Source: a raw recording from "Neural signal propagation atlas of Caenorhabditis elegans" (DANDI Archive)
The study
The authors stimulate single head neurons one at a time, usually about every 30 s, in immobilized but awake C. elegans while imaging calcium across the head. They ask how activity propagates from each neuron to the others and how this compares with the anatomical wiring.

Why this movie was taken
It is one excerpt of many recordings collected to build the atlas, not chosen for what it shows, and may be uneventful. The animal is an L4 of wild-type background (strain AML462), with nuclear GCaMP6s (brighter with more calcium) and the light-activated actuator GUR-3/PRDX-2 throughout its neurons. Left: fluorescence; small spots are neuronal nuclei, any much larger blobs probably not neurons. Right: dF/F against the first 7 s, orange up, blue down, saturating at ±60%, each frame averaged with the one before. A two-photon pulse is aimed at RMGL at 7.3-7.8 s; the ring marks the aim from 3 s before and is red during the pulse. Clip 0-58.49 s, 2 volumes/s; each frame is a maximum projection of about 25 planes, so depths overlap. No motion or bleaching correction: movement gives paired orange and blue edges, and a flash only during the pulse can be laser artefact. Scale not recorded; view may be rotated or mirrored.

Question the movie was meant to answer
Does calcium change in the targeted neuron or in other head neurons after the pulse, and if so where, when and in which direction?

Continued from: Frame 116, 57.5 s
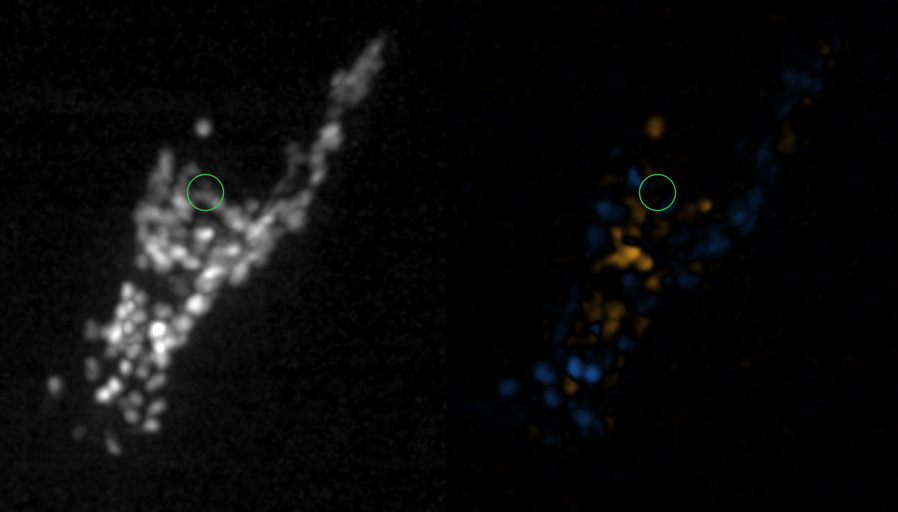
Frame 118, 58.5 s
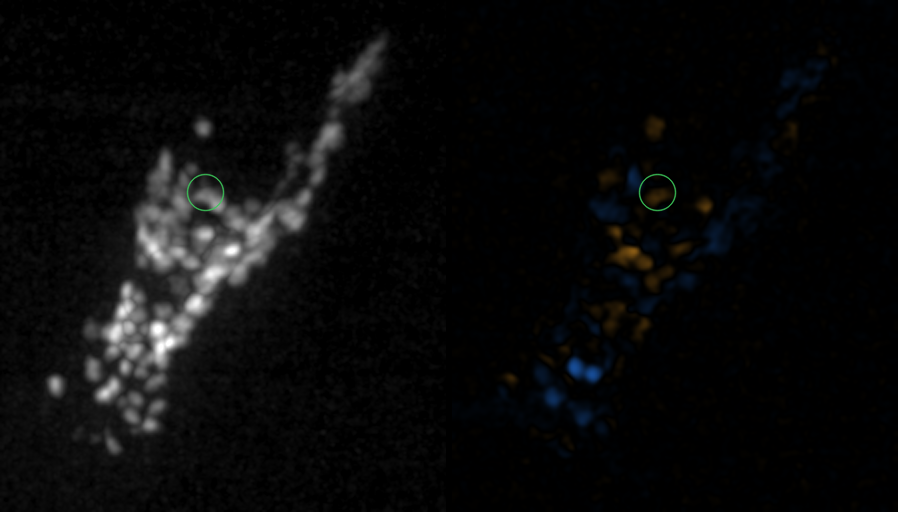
The head is probably swinging back toward its first posture as the clip ends, so the nucleus at the aim point regains a modest elevation without this being a new RMGL response. It is still near baseline at 58.0 s and fills in by 58.5 s, while the mid-ganglion cluster eases and the outermost anterior nucleus flips from below to above its average. The neuron on the anterior side of the nerve-ring gap loses the sharp brightening of 57.5 s within a second, too fast for nuclear GCaMP6s to clear, which supports a positional cause.

The low anterior pair stays clearly dim even as several neighbours recover, so a slow calcium decrease remains plausible, with lasting tilt the alternative. The isolated nucleus stays modestly raised, and the small neuron toward the ventral chain is still about 60% up.

Some 50 s after the pulse, this single trial leaves two candidates for RMGL: the neuron at the edge of the aim point, whose late transient rose from about 13.5 s and has cleared, and its neighbour nearer the aim centre, whose slower rise lasted. Neither is securely assigned or tied to the stimulus, and no spread to other neurons is established.

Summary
In the *C. elegans* head, neurons around the pharynx communicate through chemical synapses, gap junctions and peptides. Light on GUR-3/PRDX-2 should depolarise RMGL, known from other work as a gap-junction hub (PMC4440410), and nuclear GCaMP6s reports calcium with a lag. Before the pulse (7.3-7.8 s), weak changes across separate ganglia mostly fit head movement.

RMGL showed no clear early response; a faint glow during the pulse was probably laser light. Tissue around it deformed from 9.0 s and recoiled by about 12 s, probably through muscle contraction. A small neuron beside RMGL's ganglion, toward the ventral chain, rose from about 10-12 s and stayed roughly 50-60% up to the end. The isolated nucleus beyond the ganglion rose over the same seconds and partly declined. A nucleus at the edge of the aim point rose from 13.5 s, peaked near +65% at 18-19 s, fell to half by about 27 s and was at baseline by about 43 s. Its neighbour nearer the aim centre rose more slowly and stayed up, with brief positional dips. A neuron across the ganglion rose from about 17 s and faded by about 40 s. An anterior nucleus dimmed from about 15 s, joined by neighbours. The head swung between two postures throughout, which explains most abrupt changes.

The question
The movie answers only partly. No prompt calcium rise appears in the target through 13.0 s, although movement could hide a modest one. Two adjacent neurons within the aim then rise: a clear transient at the edge, starting about 6 s after the pulse, and a slower, lasting rise nearer the centre. Either could be RMGL. In another recording, targeted M2R also rose only about 4 s after its pulse, so lateness does not exclude a response, but nothing here ties either rise to the pulse.

Elsewhere, the small neuron and the isolated nucleus go up within a few seconds of the pulse, a neuron across the ganglion goes up later, and an anterior pair goes down by about 45%. One trial cannot establish spread, or rule it out.

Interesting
1. Two neighbours at the aim point behave differently, one with a transient and one with a sustained rise. RMGL may be either, with the other following through coupling, or both may be spontaneous. Confidence is fairly high that there are two neurons, low for a link to the pulse. Repeated pulses with cell identification, and *unc-31* mutants with impaired dense-core vesicle release, would help.

2. The small neuron beside the ganglion rises soonest among the sustained changes and stays up through most postures. It could be a downstream partner or be entering an active state by itself. Confidence is moderate for calcium and low for cause, because its onset overlaps the tissue deformation. Sham pulses would test this.

3. A small anterior group dims steadily, and the fall persists after the shared posture swings are subtracted. This could be a slow fall in tonic activity, by inhibition or a state change. Confidence is moderate for a calcium decrease and low for a link to RMGL. Three-dimensional tracking against a calcium-insensitive nuclear marker would separate it from slow tilt.

4. The head swings between postures despite immobilization, before the pulse as much as after it, perhaps through pharyngeal or body-wall muscle activity. Confidence is fairly high for movement and low for its source. Imaging muscle calcium alongside neurons could identify it.

